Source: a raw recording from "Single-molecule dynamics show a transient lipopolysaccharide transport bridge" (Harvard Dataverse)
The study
The authors label one subunit at a time (LptA, B, C, D or E) of the machine that carries LPS from the inner to the outer membrane and film single molecules by TIRF, which lights only the side of each cell next to the coverslip. Cells are inferred to be live Escherichia coli. Fast movies serve tracking; slower ones, like this, serve spot lifetimes.

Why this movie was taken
It is one of many lifetime recordings, here of untreated cells. Grey is fluorescently labelled LptC, the inner-membrane-anchored subunit; tag and dye are unknown. Single panel, no cell outlines, no stimulus. 150 frames, 0.50 s apart, 0 to 74.8 s, the start of a 200 s recording. The view is a spot-rich 30.7 µm square, 0.080 µm per pixel after 2x enlargement. Frames are lightly smoothed, with a static background subtracted and fixed contrast (brightest objects saturate); no bleach or drift correction. Spots are diffraction-limited, may vanish by bleaching, blinking or leaving the lit zone, and some may be dye on the glass. Brightness and spot counts are not comparable between movies.

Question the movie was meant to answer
How long do individual LptC spots stay visible in one place in untreated cells?

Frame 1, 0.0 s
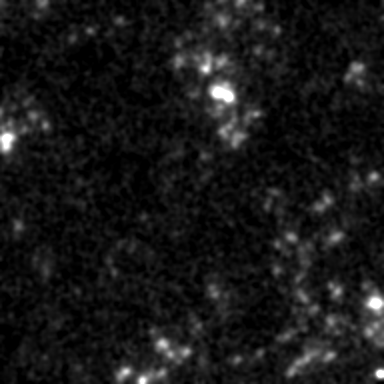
LPS is finished at the outer face of the inner membrane and must cross the periplasm to reach the cell surface. In work on *E. coli*, the ATPase LptB powers LptF and LptG, which extract LPS and pass it to LptC. LptC is held in the inner membrane by a single helix, and its periplasmic domain hands LPS to LptA, which bridges to LptD and LptE in the outer membrane. A bridged LptC should be nearly immobile, because outer-membrane proteins barely diffuse, whereas an LptC outside a bridge should wander in the inner membrane. Dwell time in one place therefore probes how long a bridge lasts, with bleaching setting an upper limit on what can be measured.

At the start, labelled LptC is spread unevenly: compact spots gather in patches a few micrometres across, with darker areas between them. One short row of merged spots is about the length of a bacterium and probably follows one cell's lit side. Most spots are dim, as expected for one or a few molecules, while a few saturate and may be several LptC together, aggregates or dye on the glass. The fainter haze could be mobile or out-of-focus LptC. A single frame cannot separate bridged from free molecules; persistence will.

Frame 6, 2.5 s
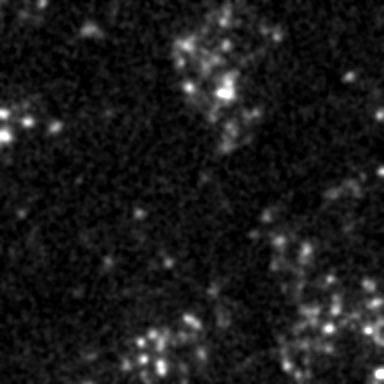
Most labelled LptC is still moving in the inner membrane, while a minority holds still. Within the patches, spots dissolve and reappear elsewhere between half-second frames. The row of merged spots has already broken up by 0.5 s, so it was a momentary arrangement of LptC rather than a stable line. At 1.5 s a similar bacterium-length streak forms near another patch and then fades, probably mobile LptC spread along one cell. Inner-membrane proteins typically diffuse a few hundred nanometres or more in half a second, enough to blur or displace a spot.

Against this churn, two dim, isolated spots in the darker central area hold nearly the same positions from 0.5 to 2.5 s. They behave as LptC in a bridge should, although with no cell outlines they could be dye on the glass. The saturated spot at the patch near the top also persists but changes shape, consistent with several molecules. A bright one at the right edge dims, and bleaching or departure would look alike.

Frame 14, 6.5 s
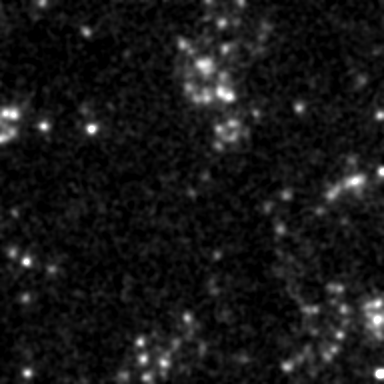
Labelled LptC keeps exchanging between short stops and movement, and the stops have very different lengths. Of the two isolated spots noted earlier, one brightens strongly from 3.0 to 4.5 s, dims at 5.0 s and is gone by 6.0 s. The other stays dim and disappears over the same second. At 4.5 s the bright one is two peaks about 0.6 µm apart, so it was not one anchored molecule getting brighter; a second LptC, or LptC moving along a cell, fits better than one label on the glass. Other stationary spots appear abruptly in empty areas; one in the upper centre-right holds from 3.5 to 6.5 s. Three bright spots along the right side outlast the whole interval, whether long-lived bridges, aggregates or dye.

Beside them, a streak about 3 µm long brightens while its internal bright points shift, probably LptC diffusing along one cell's membrane. The nearby chain of spots fades, through bleaching or departure.

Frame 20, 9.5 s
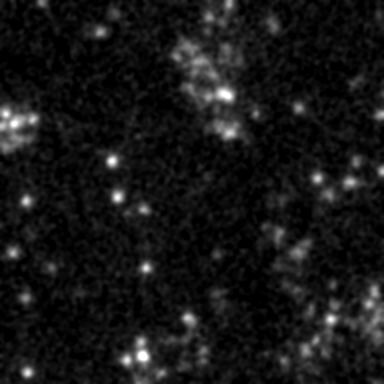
LptC stops are being sampled at both ends in this interval, with abrupt starts and abrupt losses beside stops that span it. Four compact spots near the lower left hold their places from 6.5 to 9.5 s, and the upper centre-right spot has now lasted at least 5.5 s, as bridged LptC could. A fifth lower-left spot dims at 8.0 s and is gone by 8.5 s while its neighbours stay, so refocusing of the whole field cannot explain its loss; bleaching, blinking or bridge release can.

The saturated spot at the lower right edge also largely disappears between 8.0 and 8.5 s, which fits poorly with many LptC bleaching independently; detachment or movement out of view is possible. Three spots appear together at 8.5 s in the dark left-centre, possibly fast LptC being captured, but unbound dye landing would look the same.

The 3 µm streak breaks up by 8.0 s, and one spot beside it then holds to 9.5 s, probably mobile LptC pausing.

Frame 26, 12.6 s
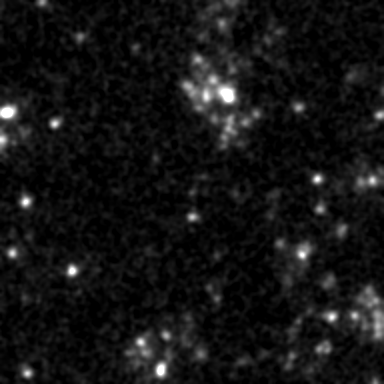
LptC's short and long stops are separating more clearly. Of the four lower-left spots, two still hold, now for at least 6 s; a third vanishes between 11.0 and 11.5 s and the fourth drops to a faint remnant by 12.0 s. The upper centre-right spot has lasted about 9 s, so these survivors are the better candidates for bridged LptC, though dye on the glass would also persist.

Of the three spots that appeared together at 8.5 s, the two brightest both weaken at 11.0 s and are gone by 11.5 s; the third wanders and fades. Shared start and end times, about 2.8 µm apart, weaken my reading of independent captures. Chance is possible, but so is one cell or fragment moving in and out of the lit zone. Another stationary spot is lost over 11.5 to 12.0 s after about 3 s, a rapid loss fitting one bleaching or releasing molecule.

Beside the left-edge patch, a faint smear becomes a fixed spot from 10.5 s and brightens at 11.5 s, probably mobile LptC stopping. The upper patch keeps rearranging internally, as expected for mostly mobile LptC.

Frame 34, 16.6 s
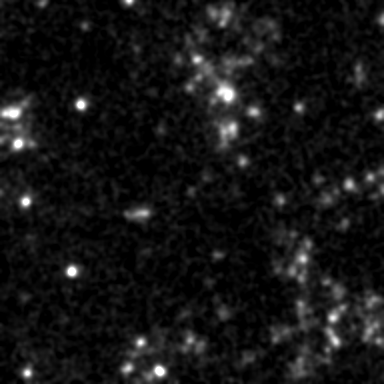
Bridge-like stops and free LptC continue side by side. The spot at upper centre-right has now held its place for about 13 s, and three on the left also hold. Another left-edge stop, fixed through 15.1 s, is gone by 15.6 s, and a bright one at centre-right that had held for about 8 s drops to near background between 16.1 and 16.6 s; such losses fit one LptC bleaching, blinking or leaving a bridge.

The LptC that stopped beside the left-edge patch flickers in place: it is missing at 13.6 s, back at 14.1-14.6 s, faint at 15.1-15.6 s, present at 16.1 s and gone at 16.6 s, always within about 0.2 µm. Blinking could do this, in which case one stop would be counted as several; so could a series of molecules stopping at one site.

Mobile LptC dominates the patches. A 4-5 µm diagonal streak crosses the upper patch at 14.1 s and soon breaks up, probably molecules along one or two cells. In the left-centre, a compact spot at 16.1 s becomes a 2 µm smear by 16.6 s, so that stop was brief, probably LptC moving again.

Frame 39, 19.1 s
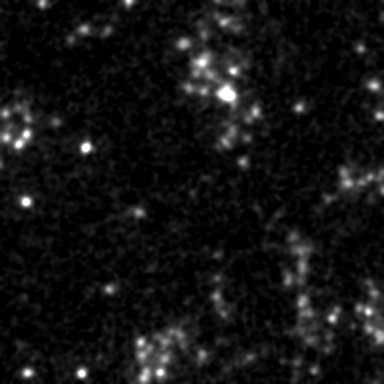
Mobile LptC keeps rearranging inside probable cells, while some isolated stops end in a way that makes them doubtful bridges. A bright stationary spot at lower left drops to a faint remnant at 17.6 s as another appears about 3.3 µm away. Half a second later a second one, at upper left, is gone as a spot appears 3.4 µm away and then brightens. These may be unrelated events, but if each is one object moving, a jump that long in half a second is too fast for ordinary inner-membrane diffusion. Dye or debris leaving and re-landing on the glass fits better, which weakens the bridge reading for isolated bright spots on the left.

The upper centre-right spot dims at 17.6 s but recovers, so this LptC candidate has held for about 15 s.

In the lower-right patch, a narrow column 3-4 µm long stays in place while its bright points shift, supporting LptC diffusing within one or two cells. One compact spot beside it holds throughout, as bridged LptC could.

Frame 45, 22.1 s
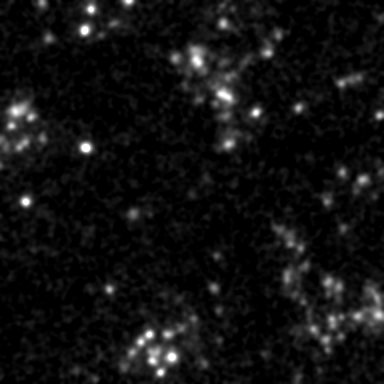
LptC's stops are ending one by one in some places and holding in others, while free molecules keep moving. Two bright stationary spots at the lower left are lost half a second apart, one by 20.1 s and the other by 20.6 s. No clear replacement appears nearby, so bleaching, blinking or release fits better than the jumps suspected earlier, though detaching dye remains possible.

The better bridge candidates are those inside patches. Beside the column in the lower-right patch, one spot keeps its position from 19.1 to 22.1 s while LptC around it rearranges; a fixed molecule among moving ones is what a bridge should look like. The compact spot noted last time also stays put but dims from 21.1 s. The column itself breaks into an oblique, patchy chain, which weakens my reading of fixed cell outlines there.

The upper centre-right candidate has now held for about 18 s. At far right, a spot at 21.6 s becomes a streak about 2 µm long by 22.1 s, probably mobile LptC.

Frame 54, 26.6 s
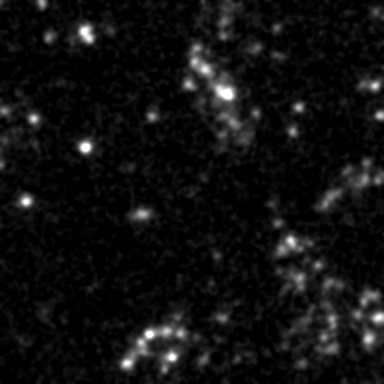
Some labelled LptC can now be followed through probable changes between roaming and stopping. Above the lower patch, a streak at 23.1 s contracts into a spot that barely moves from 24.1 to 26.6 s, dimming at the end, as expected if a mobile LptC is captured. In the left-centre, signal alternates between compact and smeared yet stays within about 2 µm. That fits LptC diffusing inside one cell better than dye fixed on glass.

Fixed stops still vary in length. The upper centre-right candidate has lasted about 23 s. A new spot 2 µm from it holds from 23.6 s onward, while one at the edge of the lower patch appears at 24.1 s and is gone by 26.6 s. In that patch a bright spot, switched on abruptly at 22.1 s, and a second one hold throughout as their neighbours change.

In the lower-right patch, the compact spot that dimmed at 21.1 s keeps its position through 26.6 s at about 60% of its earlier brightness while LptC around it forms hooks and chains. A loss of one label from two, or of one of two LptC held close together, would look like this. The left-edge patch loses most of its signal, through bleaching or departure from the lit zone.

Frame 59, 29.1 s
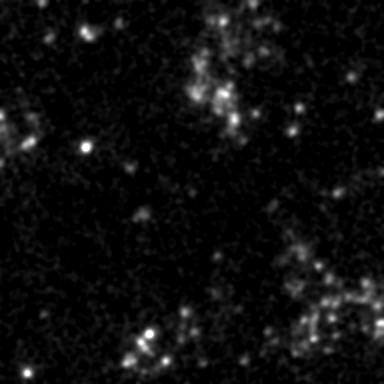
LptC keeps both of its behaviours, and two returning spots now show how dwell times can be cut short falsely. The saturated, isolated spot at left dims at 28.1 s, sinks to about a third at 28.6 s, and is back at full brightness in the same place at 29.1 s. A lower-left spot lost at 20.6 s also returns at 28.1-28.6 s, within about 0.02 µm of its old position. Label blinking in a fixed object explains both better than bridge release and recapture, and would split one stop into two; relabelling of a sticky place on the glass could also explain the slower return.

The lower-right patch has a better bridge candidate: a dim spot that holds throughout while LptC around it rearranges every half second. The upper centre-right candidate reaches about 25.5 s, and its neighbour about 5.5 s.

Mobile LptC also redistributes. The oblique streak at right condenses to a spot at 28.1 s, then disperses, and the arch in the lower patch loses its right side. Signal returns to the left-edge patch from 27.6 s, so its earlier loss was not all bleaching; LptC probably re-entered the lit zone.

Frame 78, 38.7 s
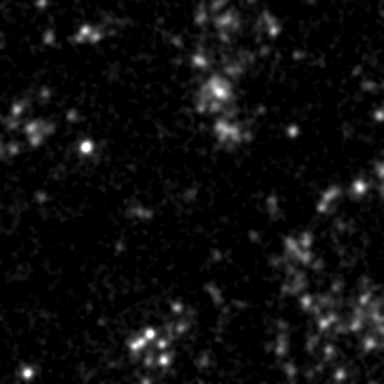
LptC's longest and shortest stops are now far apart, while mobile molecules still reshape the patches. At upper centre-right, the original stop ends between 30.1 and 31.1 s after about 27 s, through bleaching, blinking or bridge release. Its neighbour 2 µm away, present since 23.6 s, holds to 38.7 s, about 15 s. The two have nearly the same brightness, as two single labelled molecules would.

A bright spot in the lower patch stays fixed as its neighbours appear, merge and vanish, which suits bridged LptC. It could also be an aggregate or dye on the glass, as could the saturated isolated spots, which also keep their places.

In the left-centre, signal is missing at 30.6 and 32.1 s, returns as two spots, becomes one bright spot by 37.1 s and is smeared again at 38.7 s. This strengthens the one-cell reading, with LptC probably leaving and re-entering the lit side. At right, a faint streak gives way to bright spots, one elongating again by 38.7 s. In the lower-right patch, a dim fixed spot survives the rearrangement around it from 29.1 to 38.2 s and is fading at 38.7 s, as a held LptC among mobile ones would.

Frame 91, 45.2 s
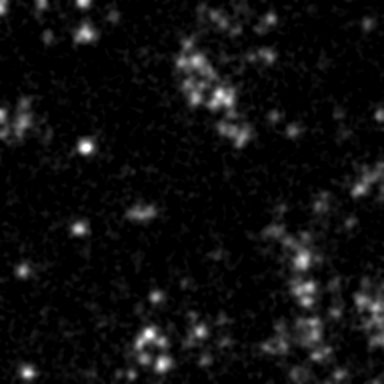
Labelled LptC now gives its clearest contrast between a held molecule and free ones. At the upper edge of the lower-right patch, one spot keeps its place from 38.7 to 45.2 s while the surrounding signal forms streaks, breaks up and reforms, as expected if one LptC is bridged and its neighbours diffuse. Another fixed spot, at that patch's lower border, also lasts throughout. The bright lower-patch spot holds as the signal around it changes from a row to a ring, and a new stop beside it lasts from 43.2 to 45.2 s. The upper centre-right candidate has now held for at least 21.5 s. It is dimmer, but isolated spots look softer at 45.2 s, so focus may contribute.

In the left-centre, LptC again goes from nearly absent to a compact spot, then to a 2 µm streak, further supporting diffusion within one cell. Farther left, a spot fixed from 43.2 to 44.2 s is gone at 44.7 s, and another appears 3.3 µm away only at 45.2 s. The half-second with neither spot makes one jumping object less likely than two unrelated events.

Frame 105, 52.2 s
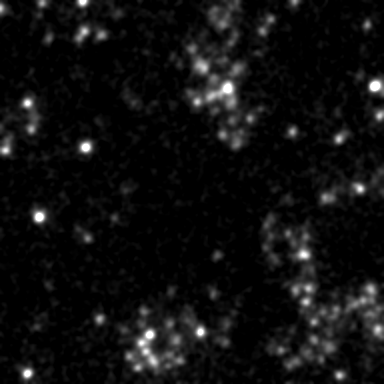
Two LptC spots about 1.2 µm apart in the lower-right patch now make the better bridge case: both keep their positions from 45.2 to 52.2 s while the signal around them forms chains and rings and breaks up. The lower one is last interval's held candidate, now fixed for over 13 s; the upper one joined it at 45.2 s. In contrast, a brighter spot just above them splits at 47.7 s, weakens, and is bright again at 52.2 s about 0.3 µm away. It may be several LptC passing or stopping in turn.

In the lower patch, the bright fixed spot and another about 4 µm away also hold as the LptC between them spreads into a ring. The upper centre-right candidate reaches at least 28.5 s and is sharp again, so focus explains part of its earlier dimming.

Two isolated left-side stops are both lost by 46.7 s, through bleaching, blinking or departure. A saturated spot appears at 51.7 s, about 7.5 s after a brief spot at the same place, to within 0.02 µm. A fixed blinking label or a sticky place on the glass fits better than chance landing or repeated capture of LptC at one bridge.

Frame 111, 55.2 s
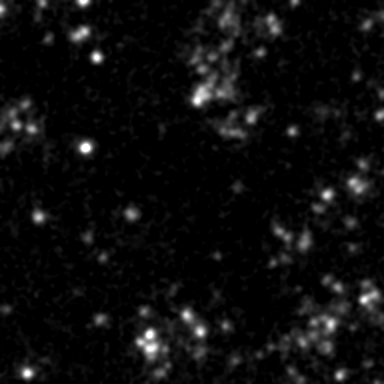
LptC's best bridge pair has ended, while stops elsewhere continue. In the lower-right patch, both fixed spots 1.2 µm apart last to 53.2 s, at least 14 s for the lower one and 8 s for the upper. The lower is lost by 53.7 s, and the upper fades over the next second. Separate bleaching or bridge releases could do this, but the signal around them clears too, so part of a cell may have left the lit zone.

At the edge of the upper patch, one spot holds and brightens through 55.2 s, possibly as more LptC stops beside it. Another held spot 2.7 µm away is lost by 55.2 s, leaving only haze, probably mobile LptC. The two fixed spots in the lower patch persist, with a new stop beside one from 54.2 s. The upper centre-right candidate reaches at least 31.5 s.

A bright isolated spot appears abruptly at upper left at 53.7 s and holds; capture of LptC or dye landing would look alike. The saturated spot that returned on the left at 51.7 s is dimming by 55.2 s.

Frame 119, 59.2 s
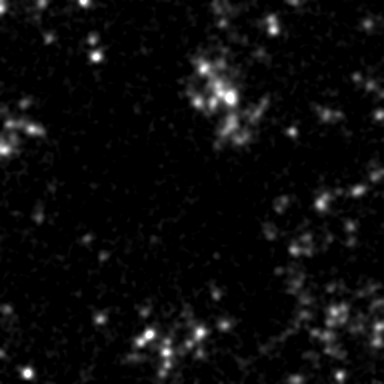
Mobile LptC now sweeps through probable cells on the right, while some bright stops end and others outlast them. Above the lower-right patch, scattered signal becomes an arch by 56.7 s and a column about 5 µm long at 57.2 s, then breaks into dim spots by 58.7 s. LptC diffusing along one or more neighbouring cells probably does this; the arch is too wide to be one normal cell's outline.

The saturated isolated spot that blinked at 28.6 s ends here: it has kept one place since 18.1 s, about 38.5 s, dims at 56.7 s and is gone at 57.2 s. That loss is quick enough for one bleaching or detaching label, although saturation hides how many it carried. The other saturated left spot, which arrived at 51.7 s, falls at 55.7 s to about a third of its brightness and stays there in place to 59.2 s. That stepwise loss fits several labels better than one bridged LptC.

The left-centre spot shifts about 1 µm, pauses, and is lost by 57.7 s, as mobile LptC could.

At the upper patch's edge, the spot that had brightened dims again but stays put, consistent with a held LptC briefly joined by others. The two fixed lower-patch spots persist, and the upper centre-right candidate reaches at least 35.5 s.

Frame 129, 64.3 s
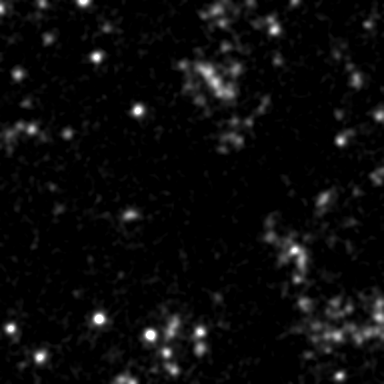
Two of the longest LptC stops end here. The upper centre-right candidate holds through 63.3 s, about 40 s in all, and is gone at 63.8 s within one frame. Bleaching, blinking or bridge release could each end it, so its lifetime is only a minimum for any bridge. A new spot appears about 4 µm away in the same half second; this is probably coincidence, but re-landing dye is not excluded. The saturated lower-left spot that returned at 28.1 s is lost after 59.7 s, about 31.5 s into its second appearance.

In the arch region at right, LptC forms a streak at 60.2 s, then an inverted V at 61.7 and 63.3 s. Its apex stays near one position in most frames and is brightest at 64.3 s, so a held LptC may sit among mobile ones, perhaps where two cells meet.

Three fixed lower-patch spots also hold while their neighbours rearrange.

A bright far-right spot is present at 60.7 s, missing at 61.7 s, back at the same place at 62.8 s and lost by 64.3 s; blinking would split such a stop. Farther left, a dim spot fixed since 48.7 s suddenly doubles in brightness at 62.8 s, so a second label has probably joined it.

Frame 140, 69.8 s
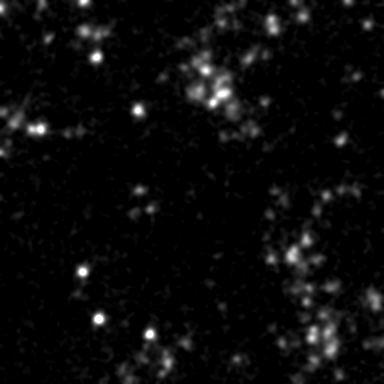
Several bright stops end here, and one held-molecule reading gets stronger. At the apex of the former inverted V, LptC keeps one position from 64.3 to 68.8 s, dimming from 66.3 s, while the signal around it spreads into a loose chain. A bridged LptC among diffusing ones should look like this. By 69.8 s the brightest signal lies about 0.4 µm away, so release or arrival of another molecule is possible.

Two very long stops also finish. A spot at the right edge, unmoved at steady brightness since 1.5 s, is lost between 66.8 and 67.8 s after about 65 s. One at the lower border of the lower-right patch is lost at 65.3 s after about 27 s. In the lower patch, the stop 4 µm from the brightest spot is gone by 68.8 s, after about 23 s. A second loses its compact form by 69.8 s; the brightest persists.

Two bright lower-left spots, 3.3 µm apart, are both lost between 66.8 and 67.3 s. A new isolated spot appears over 7 µm away by 67.8 s and brightens. At 68.8-69.3 s the far-right site that flashed in the last interval lights again in the same place. A blinking label or sticky place there explains repeated flashes better than one captured LptC.

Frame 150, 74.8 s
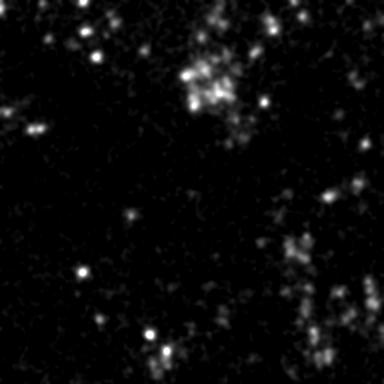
LptC still mixes free movement with stops of very different lengths, from about a second to over 50 s. In the upper patch, one spot holds from 70.8 to 74.8 s and a second from 72.3 s, while the signal around them brightens and rearranges, as bridged LptC among diffusing molecules should look. A loop about 3-4 µm wide forms below them by 71.3 s and fades; it is too wide for one normal cell, so LptC may lie along several.

The brightest lower-patch spot has now held one place for about 52.5 s and is still on. A stop 2 µm away returns at 71.3 s where one was lost at 70.3 s, as a blinking label would. In the left-centre, a spot fixed until 71.8 s gives way to signal about 1.9 µm away that creeps on. Both were lit together at 69.8 s, so they are probably two LptC, one held and one mobile. The inverted-V candidate loses its compact form by 72.3 s.

A saturated lower-left spot falls by half at 72.3 s, back to the level it had before 62.8 s, and stays in place. Two labels at one fixed site, one of them bleached or blinking, would do this. An isolated spot near the upper patch vanishes by 70.8 s. Without a bleaching control, these durations cannot be read as bridge lifetimes.

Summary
LPS leaves the inner membrane through LptB, F and G, then passes via LptC to LptA and on to LptD and E. In work on *E. coli*, this forms a bridge across the periplasm. A bridged LptC should be nearly immobile, while a free one diffuses in the inner membrane; another *E. coli* inner-membrane protein, TolA, does slow to outer-membrane mobility when coupled across the envelope (PMC5852019). The movie shows both kinds of motion, without a clear shift between them. Patch signal above background stays within about 10% until 55 s and then falls by roughly a fifth, so bleaching does not quickly empty the patches. In them, LptC forms streaks, chains and rings that break up within half a second to a few seconds (columns at 19.1 and 57.2 s, arch at 56.7 s), probably LptC diffusing in one or several cells. Other spots stop for about a second to over 60 s. The best bridge candidates hold still while neighbours rearrange, such as the lower-right pair (36.6-53.2 and 45.2-53.7 s). Some bright isolated spots blink, return or lose brightness in steps in ways that suit dye, debris or several labels better. Bridges themselves are never seen directly.

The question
Partly. Visible stops range very widely and are mostly short. Counted over the whole field, about two-thirds of spots do not stay in place for a second frame, about 3-4% last around 5 s or more, and about 18 last 20 s or more; crowding makes these counts rough. The original upper centre-right stop lasted about 27 s (3.5-30.1 s) and its neighbour about 40 s (23.6-63.3 s). A right-edge spot lasted about 65 s (1.5-66.8 s). The brightest lower-patch spot held from 22.1 s to the end, at least 52.5 s. Loss within about a second at unchanged position fits single molecules, but bleaching, blinking and release look alike. Spots that return to the same place (28.1, 51.7, 71.3 s) show that one stop can be counted as two or more. These are visible durations, not bridge lifetimes. The clip's end and background subtraction also limit the longest stops.

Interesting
1. *One probable cell switches states.* From 0.5 s to the end, left-centre LptC alternates between compact spot, 2 µm smear and absence, mostly inside one band about 2.5 by 1 µm. The same molecule may be binding and releasing, or several may alternate. Moderately sure it is one cell, unsure of binding. Test with cell outlines, faster tracking and bridge-defective LptC.

2. *Some sites are reoccupied.* A lower-left spot (5.0-20.1 s) returns at 28.1 s and a left spot (43.2-44.2 s) at 51.7 s, each within about 0.02 µm after 7-8 s dark. A far-right site flashes at least four times. This could be a fixed blinking label, sticky glass or, less likely, a lasting bridge site receiving new LptC. Low confidence in the last. Test with labelled LptD in a second colour, fixed cells and dye-only coverslips.

3. *Losses pair with appearances about 3.3-3.5 µm away* (17.6 and 18.1 s; a third pair at 44.7-45.2 s has a dark gap between). This is too far for ordinary membrane diffusion in half a second. Shifting the loss times gives such nearby pairs almost as often, so chance is the default and re-landing debris the alternative. Low confidence. Test in more movies and with untagged cells.

